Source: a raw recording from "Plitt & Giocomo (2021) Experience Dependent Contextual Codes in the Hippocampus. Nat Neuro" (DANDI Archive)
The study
Head-fixed mice run virtual linear tracks whose appearance can be blended between two extremes (morph 0 and morph 1) while hippocampal CA1 is imaged. Groups differ in which blends they saw in training; the study asks how prior experience shapes the way CA1 represents position and context.

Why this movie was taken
It samples a rare-morph mouse (trained largely on the extremes), awake female R4, CaMKII-cre, running for rewards. Two-photon imaging of the CA1 pyramidal cell layer; AAV-delivered GCaMP6f in excitatory neurons brightens as calcium rises with firing. Left: fluorescence. Right: same field, rise above each pixel's clip median divided by local noise; bright spots are active cells, fine speckle is noise. Clip 0-44.95 s, 140 frames, about 0.32 s each (5 raw frames averaged, then smoothed over neighbours, so single spikes and fast timing are lost). Pixels binned, frames rigidly aligned; scale not recorded. Laps: 12 (morph 1) to 0.5 s; 13 (morph 0) 2.8-20.2 s; 14 (morph 1) 22.8-36.5 s; 15 (morph 0.5) from 38.5 s. Rewards: 14.3 s (362 cm), 31.3 s (298 cm). Mean speed is lowest at 14-16 s (3 cm/s) and 30-32 s (13 cm/s).

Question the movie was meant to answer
Which CA1 cells are active when, and how does activity relate to track position, track appearance, running and reward?

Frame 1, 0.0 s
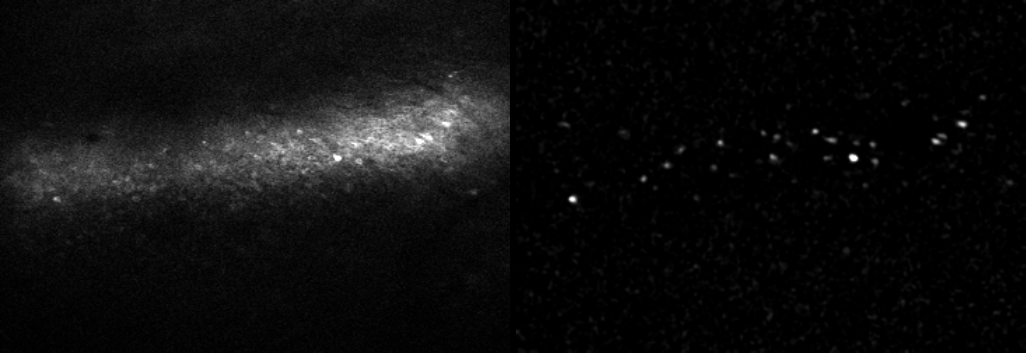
CA1 pyramidal neurons hold a sparse code here: roughly twenty cells are well above their own baselines, while most of the packed layer stays quiet. Their somata form the oblique band crossing the field, where the focal plane cuts the thin cell sheet; the dim zones on either side are probably stratum oriens and radiatum, where labelled cell bodies are few. GCaMP6f reports calcium entering as each excitatory neuron fires, and because it decays over hundreds of milliseconds, a bright soma may reflect spikes already past. Interneurons are not labelled.

In other work, CA3 and entorhinal inputs, shaped by local inhibition, let each place cell fire over a limited stretch of track, so running produces a sequence of active cells. Changing the surroundings can make the population remap. The experiment asks whether a mouse trained mostly on the extremes treats blended tracks as one familiar context or the other, and how reward and running add to this.

Now the mouse is finishing lap 12, morph 1. The active cells are scattered along the layer, with one very bright soma mid-layer, another far along the band and a small group near the opposite end. They may code the track end, but one frame cannot separate position from context or running.

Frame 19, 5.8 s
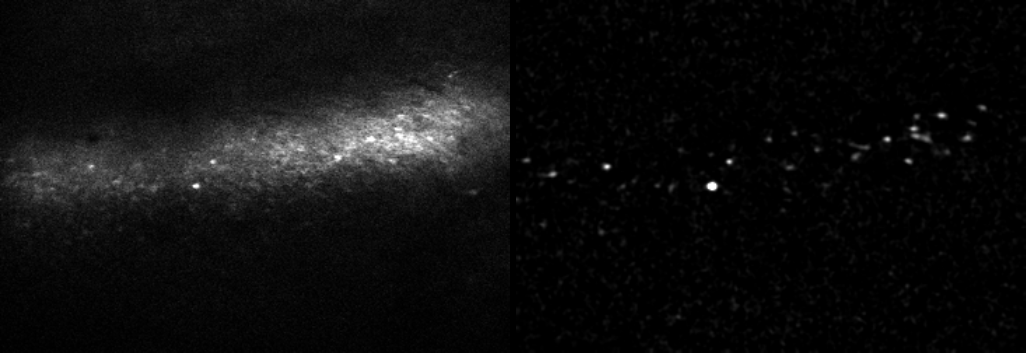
CA1 hands activity from one set of pyramidal neurons to another as the mouse leaves lap 12 and starts lap 13 in morph 0. The far-end soma active at the start falls silent within a second. The brightest mid-layer cell instead stays bright through the gap between laps and is strongest around 2-3 s. GCaMP6f decay cannot explain that, so it must keep firing; it dims after lap 13 begins and is nearly at baseline by 5.8 s. This weakens the track-end reading for that cell and suggests coding of the lap transition.

A second soma, at the dense end, peaks near 2-3 s, then others take over, several lasting only a second or two. The brightest now, in the sparser part of the layer, was just rising at 4.9 s. Successive cells are scattered through the band, consistent with place fields lacking an orderly anatomical map. Short streaks at 4.2-5.2 s hold their place and shape beside compact cells, so they are probably touching cells or processes rather than brain motion. Position and morph changed together, so remapping remains untested.

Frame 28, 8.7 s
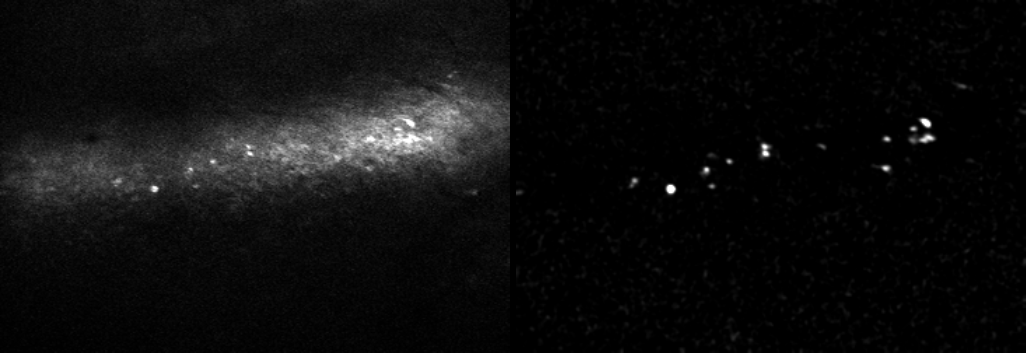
CA1 keeps passing activity between pyramidal neurons as the mouse runs on through lap 13, morph 0, with no reward until 14.3 s. The soma that dominated at 5.8 s falls to less than half its peak signal by 7.8 s but is still visible at 8.7 s, while a nearby cell in the same sparse stretch, barely visible at 6.5 s, climbs to become one of the brightest by 8.7 s. Their overlap suggests adjoining place fields, although one pass cannot separate place from elapsed time.

Elsewhere, two or three cells peak around 6.8-7.1 s and are gone by 8.4 s, when a close pair mid-layer and another soma at the dense end switch on. The steady rise of the new cells over a second or more probably reflects spikes accumulating as the mouse enters a field, not a single burst.

A small group at the dense end stays active throughout, too long for GCaMP6f decay alone, so these cells may have broad fields or a tie to running or context. The adjacent pair could simply share a field by chance.

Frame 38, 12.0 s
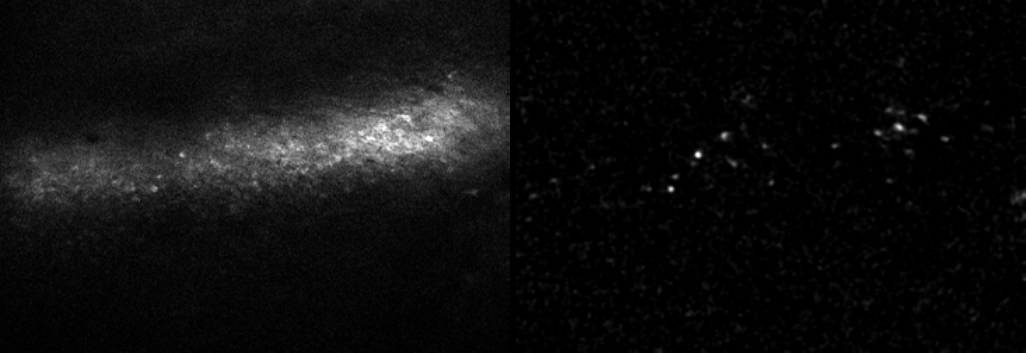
CA1 replaces most of its active set again in lap 13, and fewer strongly active cells remain by 12.0 s, about two seconds before reward. The close mid-layer pair weakens from 9.7 s as new cells join: a soma beyond the dense cluster appears between 9.4 and 9.7 s, and by 10.3 s several others are bright, including one between the pair and the cluster. That cell holds to 11.0 s and is faint by 12.0 s. Such brief, staggered activity fits place fields crossed in turn.

The bright sparse-end soma persists to 11.3 s before dropping, so it probably kept firing across a broad field. The dense cluster is not one sustained group: some members fade by 10.3 s, its brightest dims after 11.0 s, and neighbours take over. This weakens the simple running explanation, though gradual slowing, or expectation of reward in a mouse that has been licking since 11.3 s, could contribute.

At 12.0 s one newly bright soma stands out mid-layer. The layer's resting texture stays as sharp as before, so the overall lull is probably a gap between strong fields and not a focal shift.

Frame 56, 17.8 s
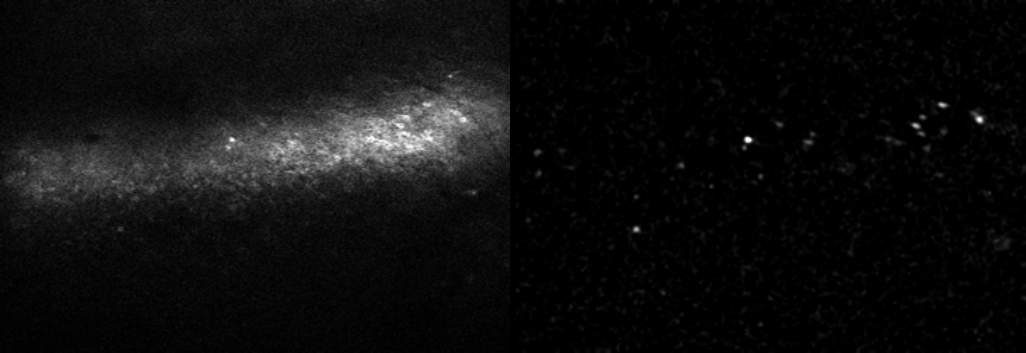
CA1 fills with activity just before reward, then thins sharply as the mouse slows. By 13.9 s active cells span the layer, including two mid-layer neighbours and a close pair at the dense end, so the 12.0 s lull was brief, as expected of a gap between fields. By 14.9 s, after reward at 14.3 s, most have faded, probably because place-field firing falls when running, and the theta drive known to accompany it, drops.

Some dense-end cells do not follow this. Two are already on before reward: one peaks near 14.2 s, declines through the slow period and flickers up again around 17.5 s, while the other dips at 14.9 s and climbs in steps to its maximum at about 17.5 s. Such activity outlasts GCaMP6f decay and argues against a pure speed signal. The mouse covers only about 11 cm from 14 to 16 s, so ordinary place fields at this spot would give the same persistence; reward, licking (to 15.7 s) or immobility remain possible. A sparse-end soma bright at 15.8 s is gone by 16.8 s; awake replay is possible, but too fast to resolve here.

By 17.8 s a mid-layer cell and one outside the main band have brightened, suggesting that sequential firing returns as the mouse moves on.

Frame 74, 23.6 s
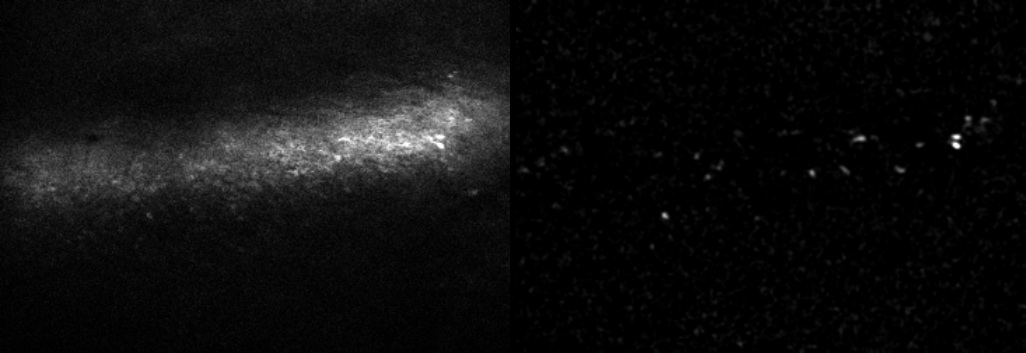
CA1 turns over its active set twice as the mouse finishes lap 13, crosses the gap and enters lap 14, morph 1. The dense-end cells that stayed active after reward fade by 18.8 s, so their firing was confined to the reward period or the track just beyond it, which a single reward cannot separate. Brief mid-layer activity follows, and few cells are strong at 19.7 s.

After the lap ends at 20.2 s, two mid-layer neighbours are bright at both 20.7 and 21.7 s and then weaken, while a far sparse-end soma is bright at 21.7 and 22.6 s and gone by 23.6 s. The gap thus has its own sequence, but not the first gap's: that gap's brightest mid-layer cell is only weakly active here and its dense-end partner stays silent. Those cells therefore do not mark lap transitions in general. The first gap followed morph 1 and this one morph 0, so gap firing may depend on the lap just finished.

Early in lap 14 a close dense-end pair dominates, replacing a different soma bright at 22.6 s. The pair was faint at the same stage of lap 13, so a track-start field favouring morph 1 is possible.

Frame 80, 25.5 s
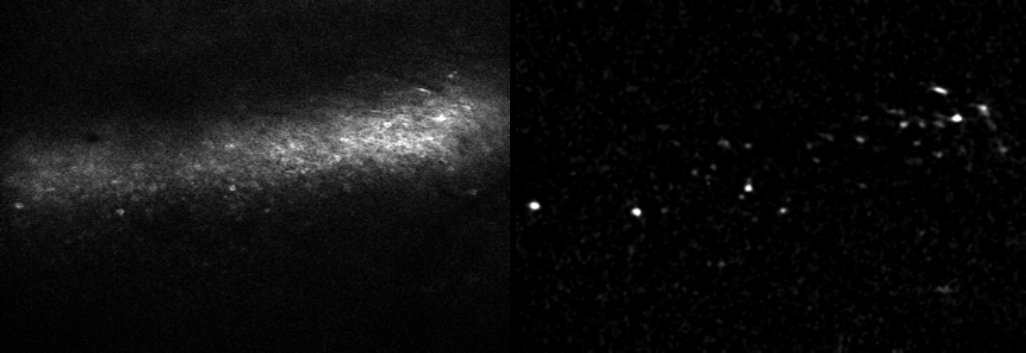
CA1 moves on to a new set of pyramidal neurons about 2.7 s into lap 14. The dense-end pair that opened the lap fades while morph 1 is still present, so these cells do not simply report track appearance; a field near the track start, perhaps one specific to morph 1, fits better. The lower cell weakens first and the upper lingers to 24.9 s, so their firing is not locked together.

As they fade, a close neighbour builds from 24.6 s to become the strongest there by 25.2 s. An elongated signal at the layer's edge follows, possibly a process or obliquely cut soma; nearby spots stay compact, so motion alone is unlikely.

Toward the sparse end, one soma drops after 24.3 s. A far-end cell rises from 24.9 s, then another brightens sharply at 25.5 s alongside a mid-layer cell. With reward still about six seconds away, this staggered handover suggests successive place fields, though elapsed time remains possible.

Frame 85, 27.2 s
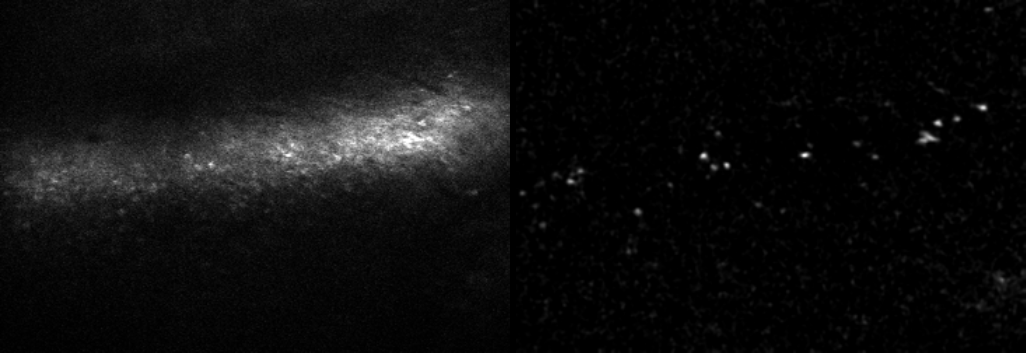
CA1 runs through another relay of pyramidal neurons as the mouse continues lap 14, with reward still about four seconds away. The two sparse-end somata that stood out at 25.5 s fade almost together between 26.2 and 26.8 s, so widely separated cells can share the end of a field. A few sparse-end neighbours and a mid-layer cell are clear by 26.2 s but weak or gone by 27.2 s, when a close mid-layer group has brightened. Two adjacent cells nearer the dense end also trade places: one peaks at 26.2 s, the other takes over by 26.8 s. Neighbours can thus have offset fields.

At the dense end, one soma peaks around 25.9-26.5 s and then declines gradually, probably mostly GCaMP6f decay after firing slows. A branched patch builds from 26.5 s, perhaps several touching cells or processes active together. The elongated signal fades over more than a second while keeping its shape, which supports calcium in a real process or soma rather than motion.

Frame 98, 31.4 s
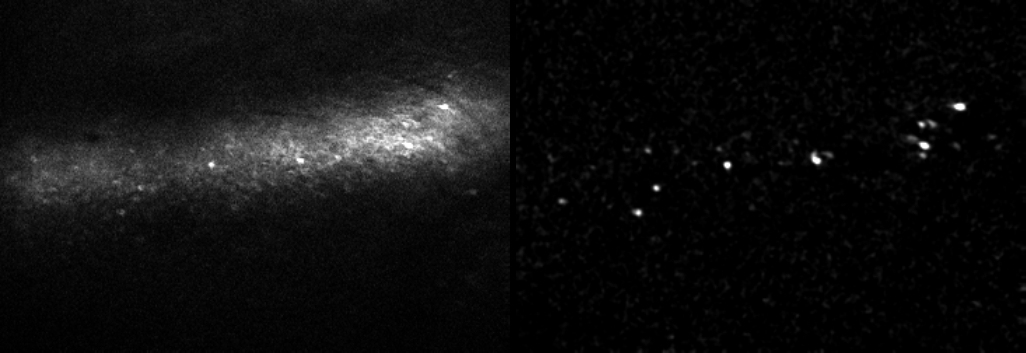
CA1 settles onto a smaller, stronger set of pyramidal neurons as the mouse approaches reward at 31.3 s and slows. The close mid-layer group narrows to one soma: its partner fades after 27.8 s, while it stays bright from 27.8 to 31.4 s. GCaMP6f decay alone cannot explain that, so it probably keeps firing across a broad field.

At the dense end, the branched patch breaks up after 28.5 s. A thin edge signal at 28.5 s gives way to a compact soma at one end, which stays bright from 30.1 s. They could be a process and body of one cell, though overlapping cells remain possible. A soma just below the patch weakens by 31.4 s as its neighbour strengthens.

That neighbour and a cell nearer mid-layer were already rising at 30.7 s, so reward cannot have started their activity. Approach to this location, expectation or slowing could. The layer does not empty with this milder slowing, and reward arrives earlier on the track than in lap 13.

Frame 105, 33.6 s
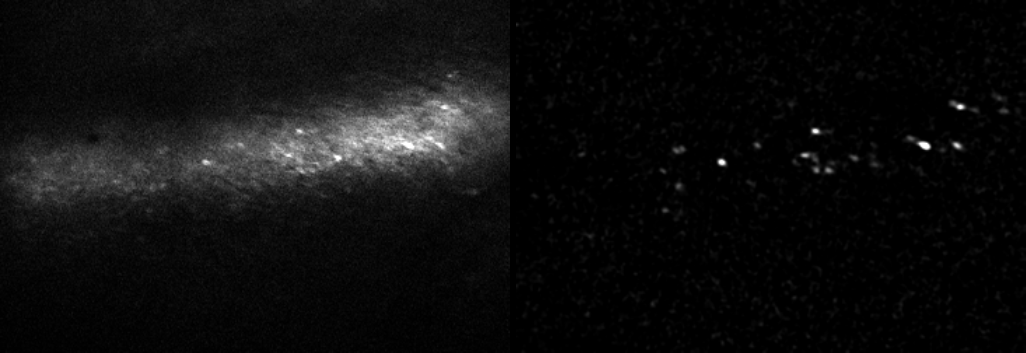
CA1 splits after the reward at 31.3 s: a few dense-end pyramidal neurons keep firing while most of the remaining active set is replaced. Three sparse-end somata and a mid-layer soma weaken over 31.4-32.3 s. By 33.0 s a bright soma lies beside the faded mid-layer cell, offset enough to be a close neighbour. It matches a cell that was bright at 12.6-14.2 s, before the lap 13 reward. Now it fires after reward, yet at nearly the same stretch of track (roughly 310-345 cm, against 320-355 cm), so it follows position across morph 0 and 1 better than reward. The strong cell nearer the dense end lasts longer, then gives way by 33.0-33.6 s to several weaker neighbours.

At the dense end, two somata already bright at reward remain so for more than two seconds, too long for GCaMP6f decay alone, although the upper one is weakening. A close pair between them fades after 32.3 s, while another soma switches on from 31.7 s, where the lower cell of the pair that opened lap 14 lay; it may have a second field. Reward or its consumption could also drive it. The cells that persisted after the lap 13 reward do not return, which argues against a shared reward signal, though track and reward location both differ.

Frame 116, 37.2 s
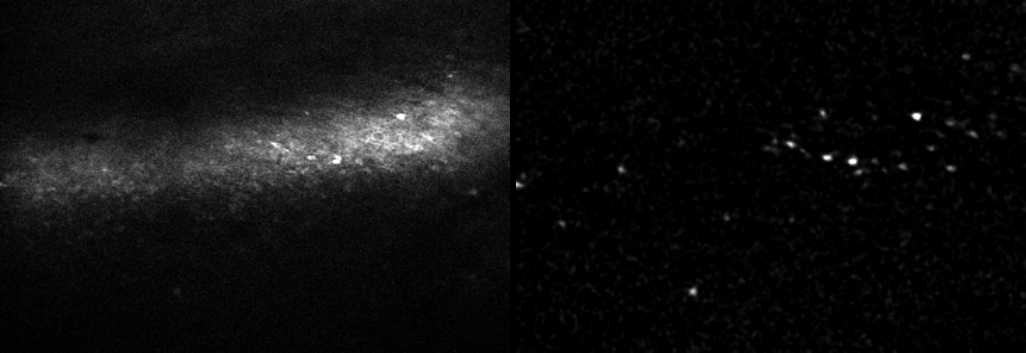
CA1 lets its post-reward activity run down, then recruits a new set of pyramidal neurons as lap 14 ends at 36.5 s. The upper dense-end soma that was bright at reward fades by 34.3 s. The lower one stays strong until then and is nearly gone by 35.6 s, so its firing, like that of the lap 13 reward-period cells, is confined to reward or the track beyond it. Few cells are strong at 35.6-35.9 s, when a different dense-end pair leads; it weakens by 37.2 s.

A mid-layer chain is rising at 36.5 s, and two of its somata dominate by 37.2 s, joined by a dense-end cell that was not evident at 36.5 s. All three match cells of the first gap, at 0.6-3.6 s, where the brightest mid-layer cell and the dense-end cell were the leaders. They did not lead the second gap. The first and present gaps both follow a morph 1 lap, the second a morph 0 lap, so this firing fits a memory of the lap just finished, or a state tied to it, better than a general lap-transition signal. An isolated spot far outside the layer may be a displaced neuron or a process.

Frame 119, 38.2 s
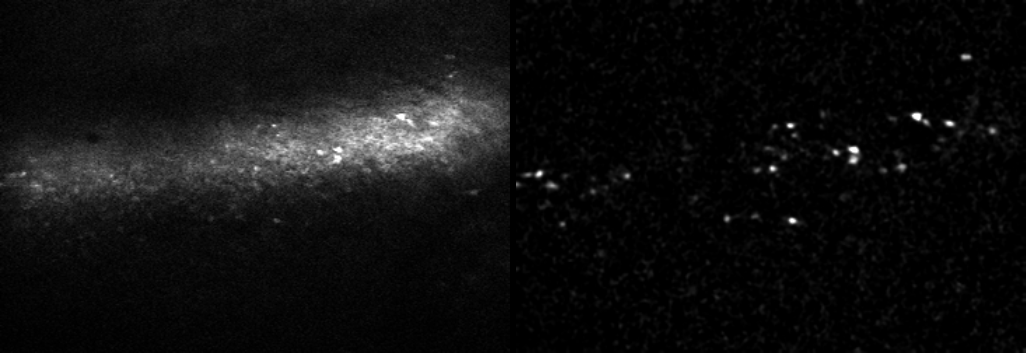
CA1 keeps recruiting pyramidal neurons through the gap before lap 15, so this turnover precedes the morph 0.5 track and cannot be a response to it. The mid-layer chain does not act as a unit: two of its somata fade over 37.5-37.8 s, while its brightest cell peaks near 37.5 s and then weakens slightly. A touching neighbour, faint at 37.5 s, is bright by 37.8 s and the stronger of the two by 38.2 s. Both were visible together in between, so this is a handover between cells, not a shift of one.

The bright dense-end soma holds throughout, probably through continued firing, and two nearby cells join it in turn. A soma outside the band climbs from 37.5 s, and several sparse-end cells appear by 38.2 s, as the isolated far spot decays. One of those sparse-end cells also came late in the first gap, after the same mid-layer and dense-end cells, so the order repeats as well as the membership. The soma outside the band was active, more weakly, in both earlier gaps, so not every gap cell depends on the preceding lap. Running, elapsed time or anticipation of the next lap could also help drive the sequence.

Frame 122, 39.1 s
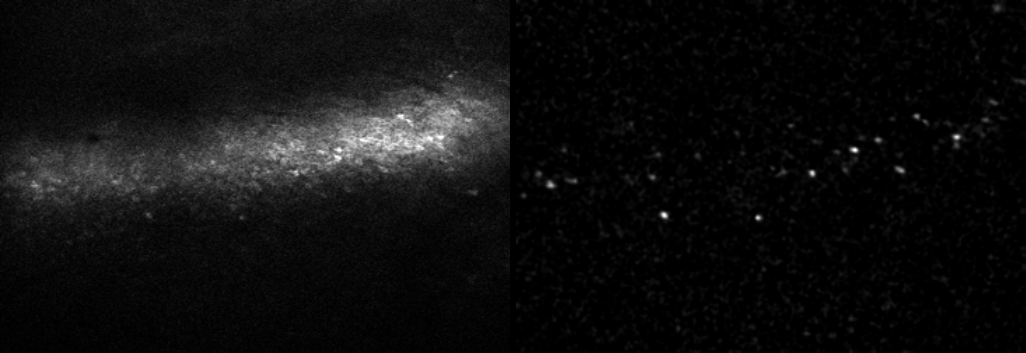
CA1 winds down its gap activity and starts a new set of pyramidal neurons as lap 15, morph 0.5, begins at 38.5 s. In the touching mid-layer pair, the earlier cell fades first, while the one that took over stays strong to 38.8 s and is dimming by 39.1 s. The persistent dense-end soma declines smoothly, probably mostly GCaMP6f decay after firing slows, and its close companion outlasts it only briefly.

Three somata on the same flank of the main band take turns: one fades from 38.2 s, a second builds from 38.5 s, and a third, faint at 38.8 s, is bright by 39.1 s. A sparse-end soma strengthens at 38.5 s and is weakening by 39.1 s, as a mid-layer cell and two touching dense-end spots emerge.

These last cells match the opening of lap 14. The dense-end spots are the same pair, now with the upper one stronger, and the third flank soma and the mid-layer cell were also active in lap 14's first second or so. The pair was faint at the start of lap 13, so CA1 enters the blended track with cells it used for morph 1 and used little for morph 0.

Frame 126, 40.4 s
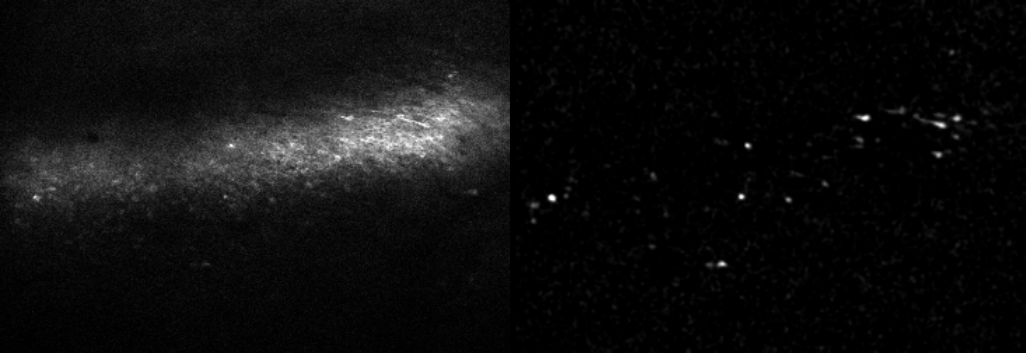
CA1 replaces its early lap 15 set within two seconds while morph 0.5 stays on, so the fading cells do not simply report the blended scene. The dense-end pair declines with the upper cell lasting longer, as the same pair did in lap 14. Mid-layer, one soma fades as its neighbour peaks at 39.5-39.8 s, and that neighbour is nearly gone by 40.4 s. The remaining bright flank soma follows a similar course, consistent with staggered place fields.

At the upper side of the dense end, a thin process ending in a brighter body builds from 39.8 s, and a soma with a short tail follows from 40.1 s. Nearby cells stay compact, so these are probably somata with dendrites lying in plane, although a small focal shift could help reveal them. Neither lies where the elongated edge signal of lap 14 was.

By 40.4 s a sparse-end soma has switched on sharply, while two mid-layer cells and one outside the band have climbed more gradually. The cell outside the band, and a dense-end soma now brightening, followed the opening pair in lap 14 too. The lap 14 order is thus being repeated under the blended scene, though the process and the sparse-end soma are new members.

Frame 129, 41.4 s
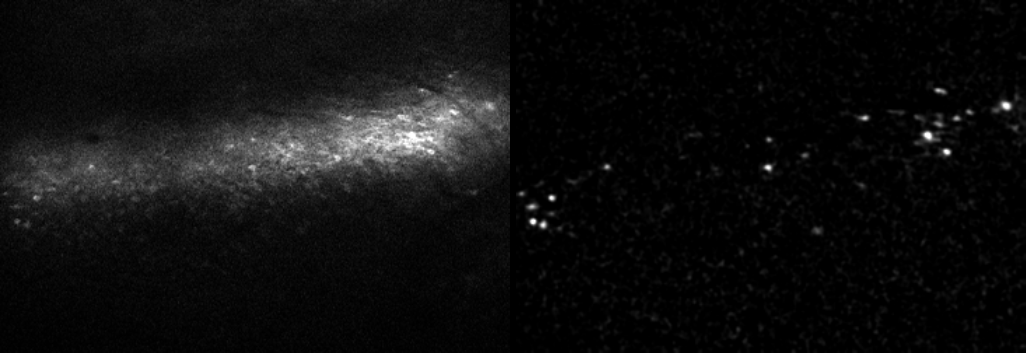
CA1 passes lap 15 activity to another set of pyramidal neurons while morph 0.5 stays on, with recruitment now strongest at the two ends of the layer. At the dense end, the thin process and its brighter body fade together while keeping their outline, which supports calcium decaying in one cell. The tailed soma also declines, more slowly. An elongated signal at the layer's edge appears by 40.8 s with the same place and slant as the one at 25.2-26.5 s in lap 14. The mouse is again roughly 110-150 cm along, so this is probably one cell or process with a field kept between morph 1 and 0.5.

Also at the dense end, a soma beside an already active neighbour appears at 40.7 s and outshines it by 41.1 s. A central soma and one at the layer's far end build more gradually to 41.4 s. This stagger fits place fields entered in turn better than a common speed or arousal signal.

At the sparse end, the soma that switched on by 40.4 s stays bright to 41.1 s, then weakens as close neighbours join one after another. One of these was also active at this stretch in lap 14. The two mid-layer cells and the one outside the band decline, while a different mid-layer soma becomes prominent only at 41.4 s.

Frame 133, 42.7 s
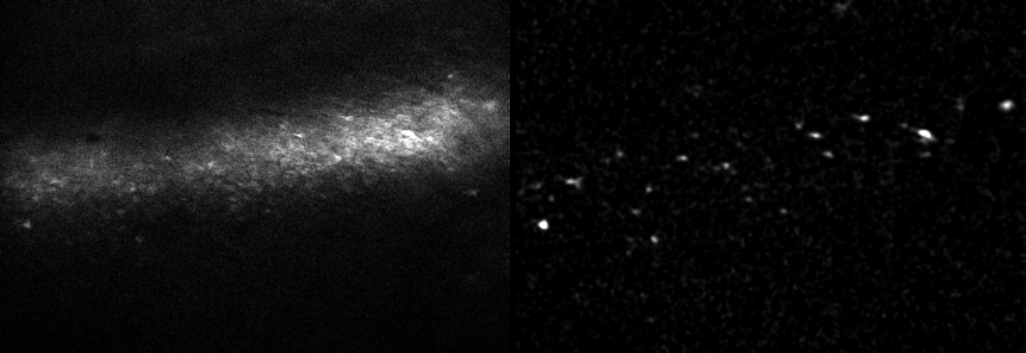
CA1 narrows its active set about 3-4 s into lap 15, then recruits a new group along the layer while morph 0.5 stays on. At the dense end, several weaker neighbours of the central soma fade by 42.0 s, but that soma stays strong throughout, too long for GCaMP6f decay alone, so it probably keeps firing across a broad field. Its outline lengthens slightly, perhaps because a touching cell or process joins it. The far-end soma holds to 42.4 s and then dims.

The mid-layer soma that became prominent at 41.4 s is nearly gone by 42.4 s, as two somata between it and the dense end climb from 42.0 s and a tailed neighbour strengthens again. At the sparse end, one of a close pair drops out by 42.0 s while its partner stays bright, and a branched signal nearby, probably a soma with processes, builds from 41.7 s.

Neighbours parting ways argues against a common running or arousal signal and fits offset place fields. Elapsed time remains possible.

